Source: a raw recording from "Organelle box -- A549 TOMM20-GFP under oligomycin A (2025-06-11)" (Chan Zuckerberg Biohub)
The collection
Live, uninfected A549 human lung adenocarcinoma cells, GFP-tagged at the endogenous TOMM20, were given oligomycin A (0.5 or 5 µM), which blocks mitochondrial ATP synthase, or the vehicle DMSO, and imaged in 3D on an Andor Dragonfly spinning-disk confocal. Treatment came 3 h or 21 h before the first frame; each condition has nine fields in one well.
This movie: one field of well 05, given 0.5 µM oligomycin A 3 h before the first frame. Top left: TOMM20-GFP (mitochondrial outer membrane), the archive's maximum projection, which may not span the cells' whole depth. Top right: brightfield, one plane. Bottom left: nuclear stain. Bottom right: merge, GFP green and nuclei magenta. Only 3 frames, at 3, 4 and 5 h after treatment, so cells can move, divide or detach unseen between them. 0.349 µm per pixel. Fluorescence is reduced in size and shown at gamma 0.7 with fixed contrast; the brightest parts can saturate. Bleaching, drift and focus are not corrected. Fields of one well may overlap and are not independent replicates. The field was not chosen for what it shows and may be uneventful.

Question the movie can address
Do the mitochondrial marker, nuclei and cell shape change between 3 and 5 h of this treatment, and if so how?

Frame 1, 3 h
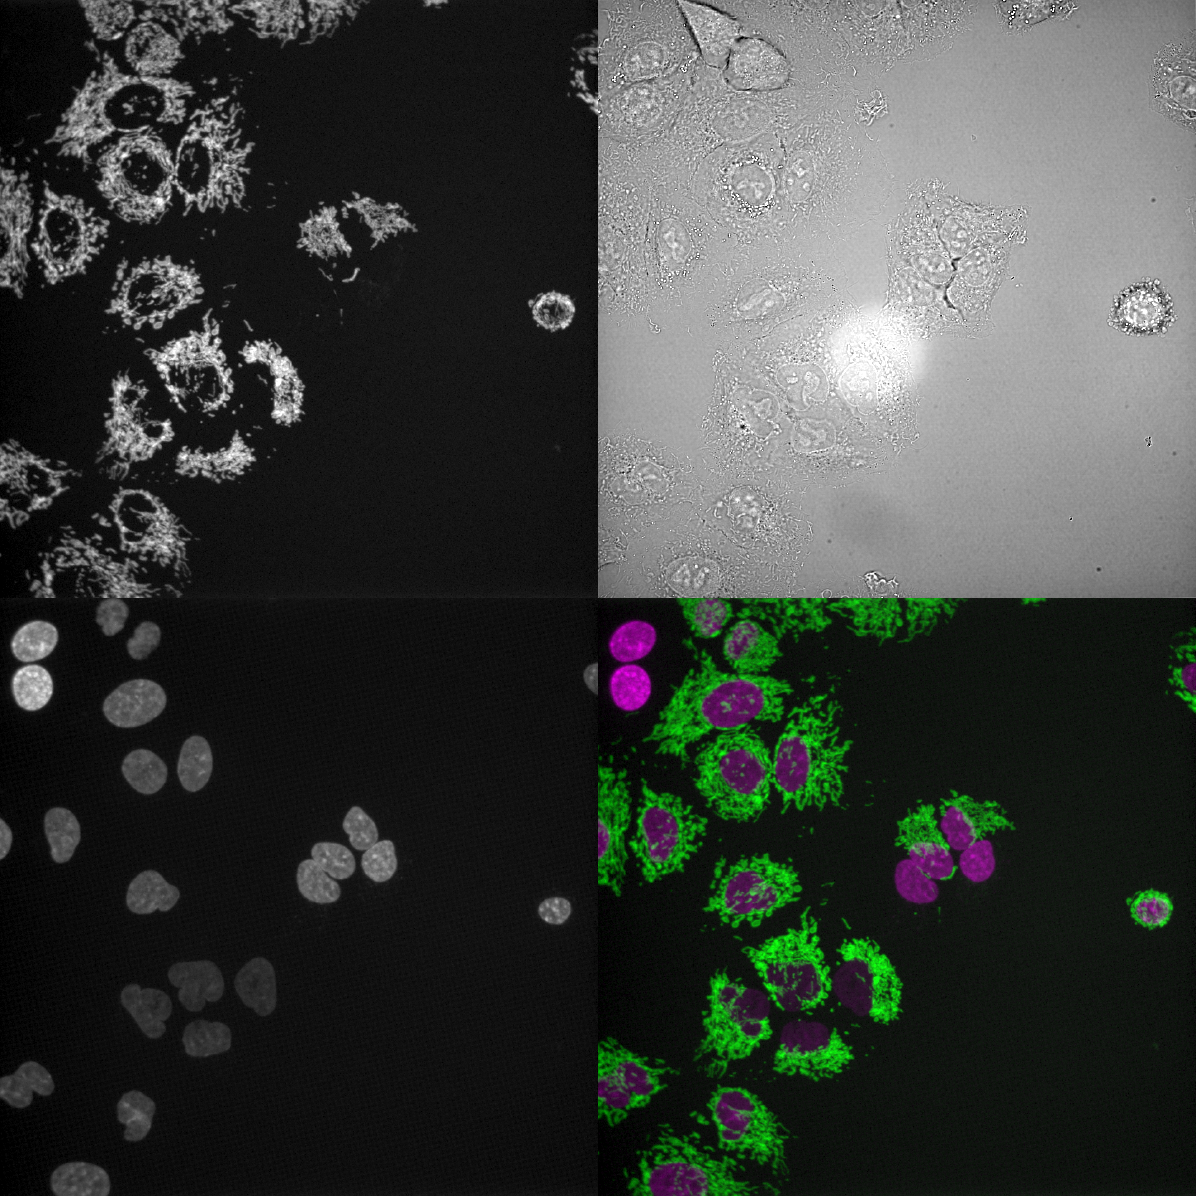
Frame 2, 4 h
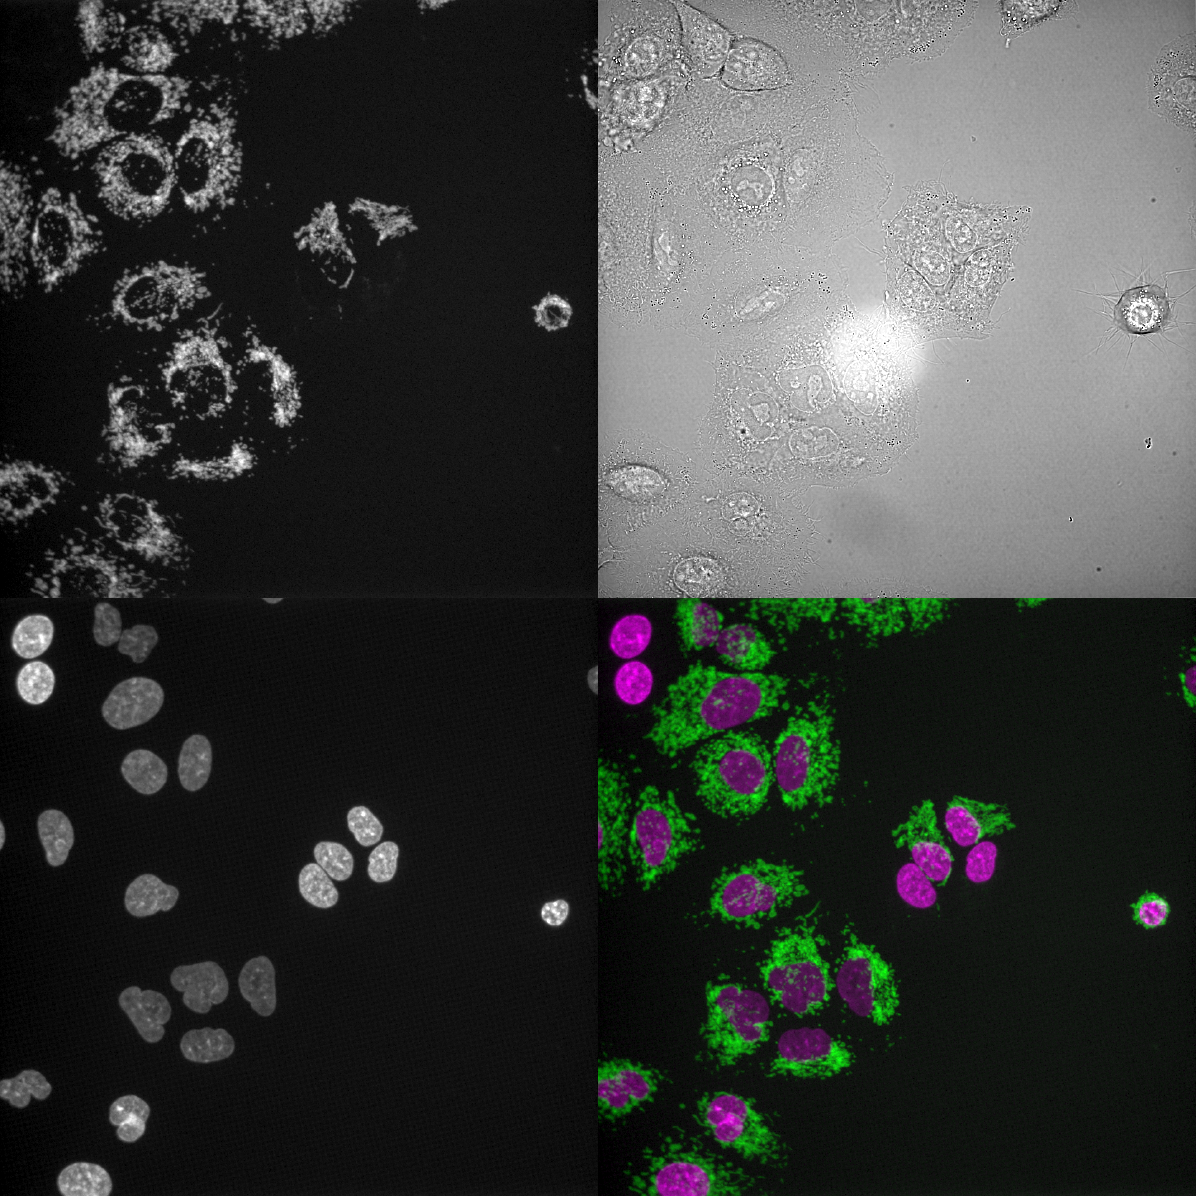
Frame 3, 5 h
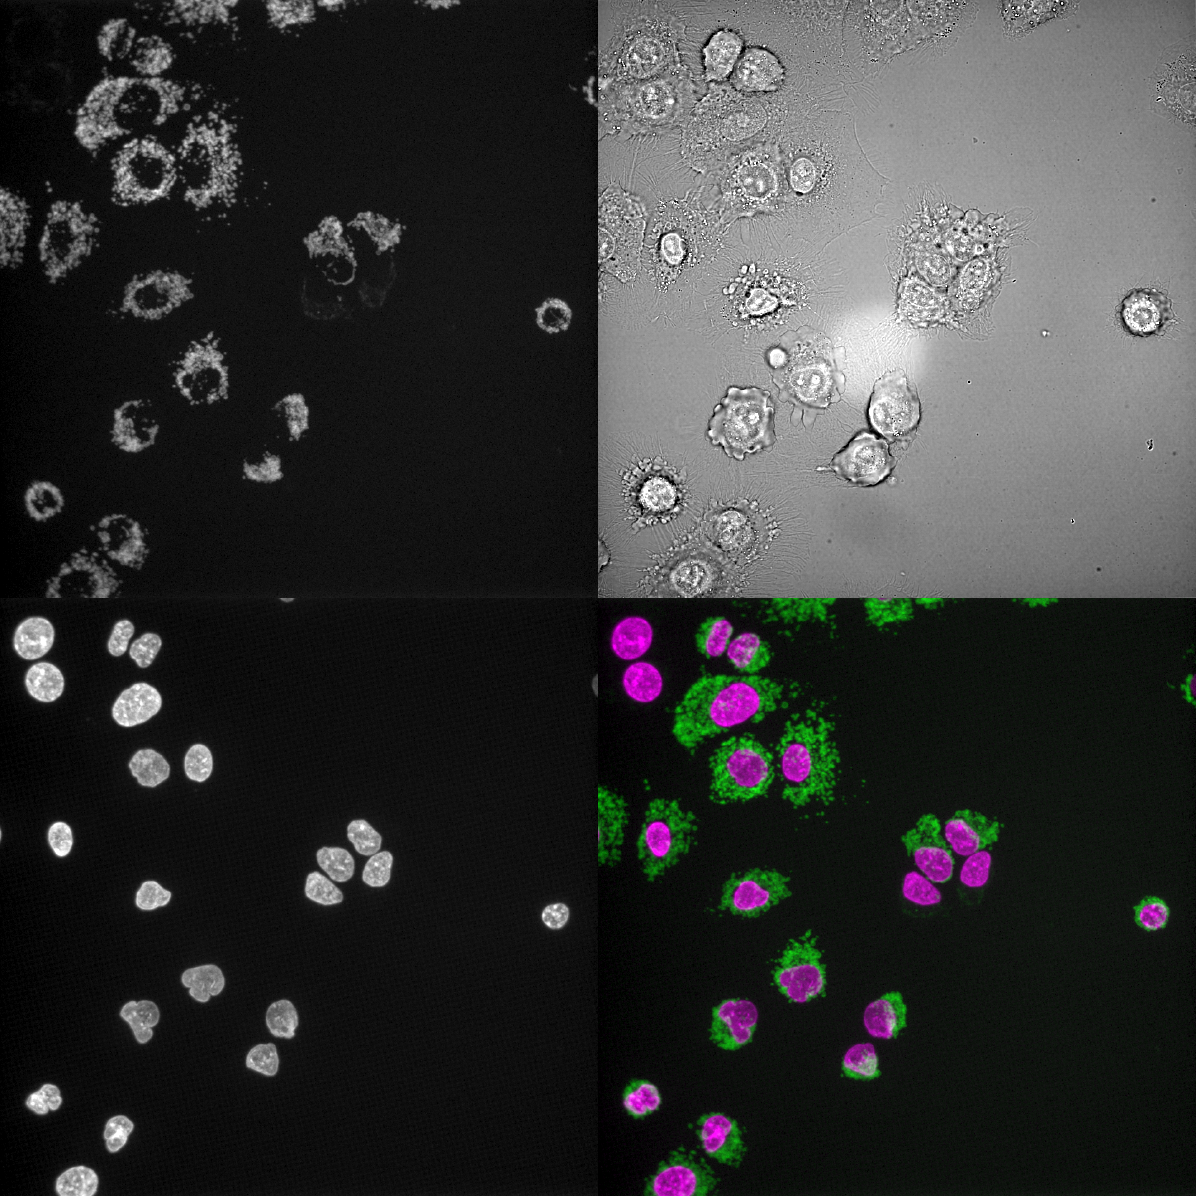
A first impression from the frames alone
Nuclei shrink and turn refractile while mitochondria stay spread out. Seen: by 5 h these two nuclei are clearly smaller and brighter, and brightfield shows them as bright, sharply outlined ovals. Their TOMM20-marked mitochondria still lie well out in the cytoplasm, unlike those in the rounded lower cells. Inference: retraction of the whole cell explains this poorly. The nucleus may lose volume itself through water or ion loss or early condensation, or the cell may dome only around the nucleus. The notes treat nuclear narrowing mainly as a consequence of cell retraction, so these cells test that view.

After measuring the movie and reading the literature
Some nuclei narrow while mitochondria stay spread
Between 4 and 5 hours after a drug that blocks mitochondrial ATP production, two lung cancer cells' nuclei shrank to about half their outline area while their mitochondria stayed largely spread, but flat pictures cannot tell whether the nuclei lost volume or became rounder and taller.

The test that would settle this, nuclear height or volume, cannot be run on these flat movies. What can be checked is the picture, and it holds for both named cells.

Oligomycin A blocks mitochondrial ATP synthase. At 3 and 4 h most cells here are flat; by 5 h many have rounded. In the left-margin cell nuclear area fell from 176 to 84 µm², and in the right cell of the upper pair from 186 to 108 µm², after 4 h. Brightfield shows the same narrowing with a sharp bright edge, so a dye or plane effect is unlikely. Three rounded cells with similar nuclear loss kept 29-37% of their mitochondrial footprint; these two kept 67% and 82%. At a stricter threshold it was 68% and 58%, and fibres at the margins show that they too withdrew partly.

How common is it? By a fixed rule set after seeing the data, 24 of 58 tracked nuclei at 0.5 µM fell below 0.65 of their area, and 8 of those 24 kept at least 0.78 of their mitochondrial radius; at 5 µM the numbers were 22 of 26 and 6 of 22. Two fields overlap. Most narrowed nuclei therefore sit in retracting cells; the named cells are a minority pattern. In DMSO 2 of 21 scored low, and both look like segmentation errors. There is one well per condition.

Cause is untested. I favour a flat nucleus becoming rounder and taller: all five spread examples became rounder, and their 5 h areas need no volume loss if the focal nuclei began 4.9 or 6.8 µm high. Nuclei are known to follow cell spreading at constant volume (PMC8730821, a check, the nearest paper). Against this, aspect ratio fell in only 6 of 16 and 5 of 10 nuclei in the two non-overlapping 0.5 µM fields, and the smooth outlines do not show the wrinkles that constant-volume rounding predicts (PMC12910434). True volume loss is nearly as open. Texture did not coarsen, which argues against late condensation only.

Stain brightness does not decide it. Its sum nearly doubled at 0.5 µM, stayed level in DMSO and fell to 0.64 at 5 µM, so neither dose nor narrowing explains it simply.

A projection can hide a nucleus growing taller, but would not make it narrower. The record has no paper. What is left as new is the case: A549 cells under oligomycin, 4-5 h, smooth narrow nuclei in a minority of cells with spread mitochondria. Height in the archive's 3D stacks would decide.

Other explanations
1. True nuclear volume loss (water or ion loss, energy-linked compaction, early condensation), about 35%. For: smooth refractile nuclei, area loss without rounding in two fields, larger loss at 5 µM (median 0.52 against 0.64-0.76), chromatin compaction on ATP depletion (PMC3694102). Against: texture CV not raised, so no clumping; isotropic shrinkage would need 56-67% volume loss; energy deprivation compacted HL-1 chromatin without significant volume change (PMC4635527). Mixed cases possible.
2. Ordinary whole-cell retraction alone, about 12% for the named cells. For: 16 of 24 narrowed nuclei at 0.5 µM kept under 0.78 of mitochondrial radius; area and hull ratios correlated in the overlapping field (rho 0.57, p 0.004); focal cells did retract partly. Against: no such correlation in main (rho -0.04), and focal retention exceeds that of rounded cells with equal nuclear loss.
3. Artefact, about 3%. Brightness alone would not shrink a self-scaled outline. A single plane or truncated stack could cut a risen nucleus into a smaller section, but brightfield size shrank too. A projection cannot show height, so it could hide doming, not create the narrowing.
4. Light plus dye as co-factor: untested. DMSO mitochondria also fragment somewhat, but DMSO nuclei mostly keep area (0.91).
Stain brightening is a separate, unexplained issue: integral median 1.96, 1.84, 2.25, 2.11 at 0.5 µM, 1.05 in DMSO, but 0.64 at 5 µM. So it does not simply follow dose or narrowing. More dye uptake or failed efflux is a guess; the fall at 5 µM counts against a simple version. Area-stain correlations across nuclei were weak and of mixed sign (-0.36 to 0.49).

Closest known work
Nearest, PMC8730821 (opened): nuclei flatten with spreading and are round in round cells, at constant volume. Same: nuclear outline follows spreading. Differs: no oligomycin; here mitochondria stay largely spread.
PMC12910434 (opened): F-actin disruption rounds endothelial nuclei at constant volume and wrinkles the lamina. Differs: cell, drug, smooth outlines here.
PMC10165398 (opened): HeLa cells losing adhesion round and leave retraction fibres. Differs: enzymatic detachment; passages read show no nucleus-led narrowing.
PMC3694102 (opened): ATP depletion compacts HeLa chromatin. Differs: azide plus deoxyglucose, minutes, compaction rather than area in passages read.
PMC4635527 (opened): oxygen and nutrient deprivation compacts HL-1 chromatin without significant nuclear-volume change.
PMC4284736 (opened): photodynamic necrosis gives small condensed HeLa nuclei. Differs: photosensitiser, condensed chromatin.
PMC3206937 (abstract only): blocking glycolysis restores retention of transporter substrates; a lead only for dye.
Left as new: only the case, A549 under oligomycin at 4-5 h with smooth narrow nuclei in a minority of cells whose mitochondria remain spread.

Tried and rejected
Dropped: "nuclei narrow before the body rounds" (no frame after 5 h, and only 8 of 24 narrowed nuclei meet the spread rule). Dropped: "stain rises with drug" (5 µM integral fell to 0.64). Automatic hulls were noisy, with neighbours leaking in (left cell 1.11); hand windows depend on my choices. The 0.65 and 0.78 cut-offs were set after seeing the data; automatic territories can inflate or deflate radii, and may mis-score crowded cells. Nucleus-mitochondria gap is near pixel scale in focal cells (0.6 to 1.3, 0.7 to 1.0 µm) and not relied on. Size-dependence of area loss as a test of flattening was of mixed sign. Nuclei are not independent, so p values describe fields, not replicates. Five movies were opened; frames of two unopened movies were on disk and not used. All ten searches were used.

